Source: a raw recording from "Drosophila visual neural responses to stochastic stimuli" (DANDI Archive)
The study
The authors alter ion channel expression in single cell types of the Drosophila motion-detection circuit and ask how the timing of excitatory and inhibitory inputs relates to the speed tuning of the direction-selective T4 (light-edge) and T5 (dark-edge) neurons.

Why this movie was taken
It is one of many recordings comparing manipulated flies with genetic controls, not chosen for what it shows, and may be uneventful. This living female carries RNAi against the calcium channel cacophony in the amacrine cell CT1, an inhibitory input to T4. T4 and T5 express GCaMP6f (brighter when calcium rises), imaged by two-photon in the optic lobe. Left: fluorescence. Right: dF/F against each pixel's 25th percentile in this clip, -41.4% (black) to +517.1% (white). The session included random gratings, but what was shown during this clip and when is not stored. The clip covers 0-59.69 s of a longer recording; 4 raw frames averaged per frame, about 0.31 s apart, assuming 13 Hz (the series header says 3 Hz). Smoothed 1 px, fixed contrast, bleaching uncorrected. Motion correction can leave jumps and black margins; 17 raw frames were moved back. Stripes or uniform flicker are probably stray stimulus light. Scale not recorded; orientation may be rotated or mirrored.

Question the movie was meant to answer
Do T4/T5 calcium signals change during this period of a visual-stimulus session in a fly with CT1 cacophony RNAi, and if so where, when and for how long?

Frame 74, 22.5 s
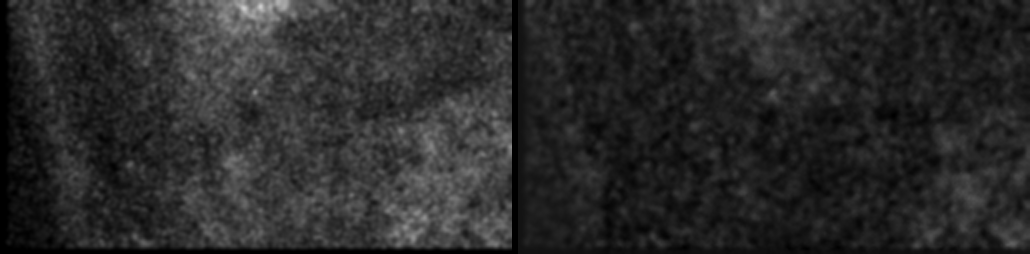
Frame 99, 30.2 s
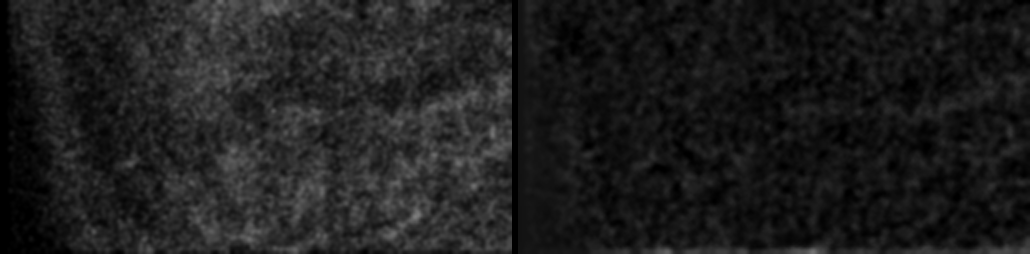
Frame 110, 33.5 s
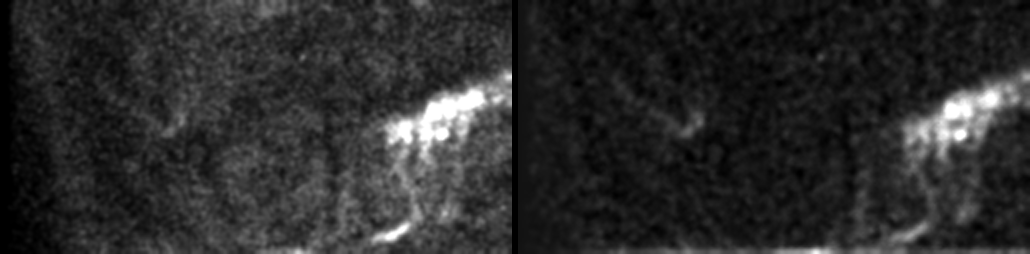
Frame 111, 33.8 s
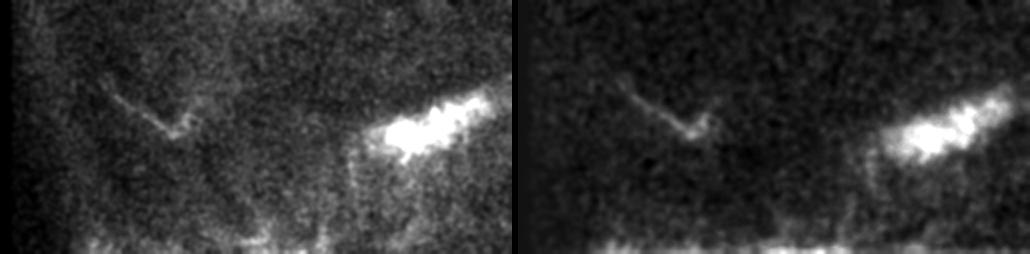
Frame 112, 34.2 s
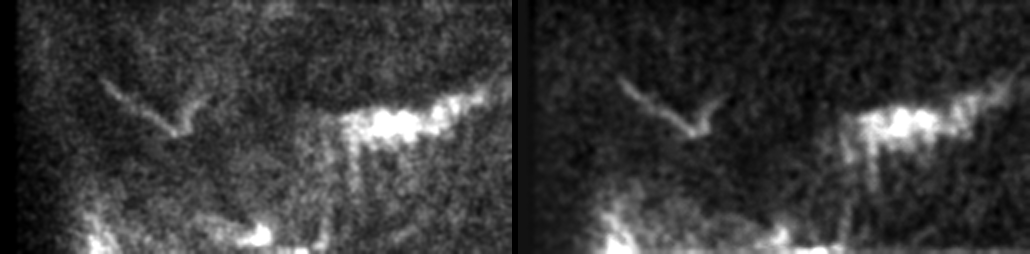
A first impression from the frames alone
The weak, non-travelling brightenings may be locked to a stimulus cycle of about 24 s. Seen: the arched process and upper outer band rise together near 20.0 s and again near 44.0 s, in nearly the same form. The brightening near 16.0 s has a weaker possible counterpart in the same central place at 39.4-40.9 s. Both pairs are about 24 s apart. The strong waves are about 12 s apart within each direction (cluster at 12.0 and 24.3 s, field-edge layer at about 33 and 45.3 s), so 24 s is close to two steps. The notes read these events as depth change or fly state. Inference: they may be responses to an unrecorded part of the stimulus, such as motion along another axis that drives layers mostly outside this plane. There are only two repeats of each, and the tissue shifts slightly at 16 and 20 s.

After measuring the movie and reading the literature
Weak flashes are not shown to be cyclic
In one fly's visual motion centre, three faint brightenings of the same region do not follow a 24-second cycle and do not recur in five other flies; two of the three came exactly when the brain shifted, though the cause is untested.

The deciding tests could not be run: there is no stimulus log, no longer recording, no static channel and no eye tracking. What follows rests on one 60 s clip and five others.

T4 and T5 axons in this fly show two kinds of signal. The strong ones are waves that sweep across the field and follow the stimulus: in five other flies of several genotypes, strong responses come near 12, 33-36 and 46-48 s after onset, and this fly correlates at 0.85 with their mean, above all shifted versions. Background brightness also cycles near 24 s in most movies. A shared clock near 24 s is therefore real; it is the experiment.

The finding concerns weak brightenings between waves. They exist: an arched central process and the upper outer band rise 27-63% at 16, 20 and 44 s while a lower band and a control area do not. But 24 s locking is not supported. One of two claimed pairs fails, since nothing matching 16 s occurs near 40 s (r=-0.28). The 16 s event instead matches 44 s, 28 s later, better than 20 s does (0.76 against 0.64). The patch beside the curved layer does not repeat at 44 s. None of five other flies repeats the pattern across 20 and 44 s (r -0.06 to 0.26, against 0.69 here). Some results lean the other way: one control fly has an event at 20.3 s and another a modest 16-20 s match, but neither recurs at 44 s.

Two of the three events, at 20 and 44 s, coincide frame by frame with a widening of the blank strip left by motion correction. The correlation in bright windows is 0.71 (p=0.0015); it stays 0.59 without the 44 s event but vanishes (0.14) without all three. This is post hoc. The 16 s event has no clear shift, and four of eight shifts in the clip bring no brightening, all in dim phases or at a wave's end. Other flies show no consistent movement effect. So movement is the leading explanation, not a proven one.

Processing could contribute: four-frame averaging and restored frames can blur or displace tissue, and a 60 s excerpt gives only two chances per phase. Averaging alone does not explain it, because the events last three or more displayed frames, are local, and a stronger brightening at 35.1 s left almost no margin. Depth shift remains possible; a similar displacement at 7.7 s raised the regions only 5-7%, weak evidence against it. Self-generated retinal movement, known to drive HS/VS cells (PMC10103069), is plausible but untested here. The source paper could not be opened.

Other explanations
1. Weak stimulus-locked responses, on a 24 s cycle or finer grid: about 17% (24 s about 10%). For: 20 and 44 s are 24 s apart; the strong-response and background envelope does repeat near 24 s (autocorrelation 0.75); one control fly has an event at 20.3 s; 12.0, 16.0, 20.1 and 44.1 s lie near multiples of 4 s. Against: no event at 40 s, none of this pattern at 24, 28, 32 or 48 s, no repeated pair in 5 of 5 other flies. Different planes and fields of view could hide it, and a changing edge direction could prevent exact repeats (waves run left to right at 12 s, right to left at 34 s).
2. Spontaneous or state-dependent T4/T5 activity with the shift incidental: about 15%. For: the 16 s event lacks a clear shift; all three fall in the brighter phase. Against: tight timing at 20 and 44 s.
3. Brightening misled the registration: about 6%. Against: stronger brightening of the same regions at 35.1 s left bottom margin 0-1 px; margins rise without brightening 4 times.
4. Noise, bleaching, scaling: under 2%; the events are 8-18 MAD and local.

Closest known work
PMC10103069 (opened, passages), the nearest: spontaneous retinal saccades under 1 degree evoke direction-selective voltage responses in HS/VS cells with a stationary grating; weak, opposite-sign responses with a uniform screen or darkness. Same: brief lobula-plate motion-pathway activity possibly tied to self-movement. Differs: eye movement was measured there and cells are HS/VS; here only a brain shift, in T4/T5 calcium. Left as new: nothing established.
PMC10522332 (opened, passages): T4/T5 calcium responses to gratings, regions classed by light/dark edges; no such events in passages read.
PMC13211874 (opened, passages): T4/T5 flash and bar responses under C2/C3 block; not these events.
PMC5559509, PMC12214772 (abstracts only): tissue motion confounds two-photon calcium signals; same artefact class.

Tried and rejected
Peak detection and lag scan of regional traces; pattern similarity in six movies; template projection; cross-fly alignment with shift null, strong waves as positive control; margin test with shift null, leave-event-out and count of all margin excursions. The same margin test in the five others gave r from -0.34 to 0.40: no support for a general movement effect, though their quiet-window bottom shifts were 4 px or less. Pixel registration was too jittery at 2 px steps to confirm the margins independently. A first registration attempt failed on a library argument. Darkest-pixel stray-light timing was suggestive but mixed with tissue signal.

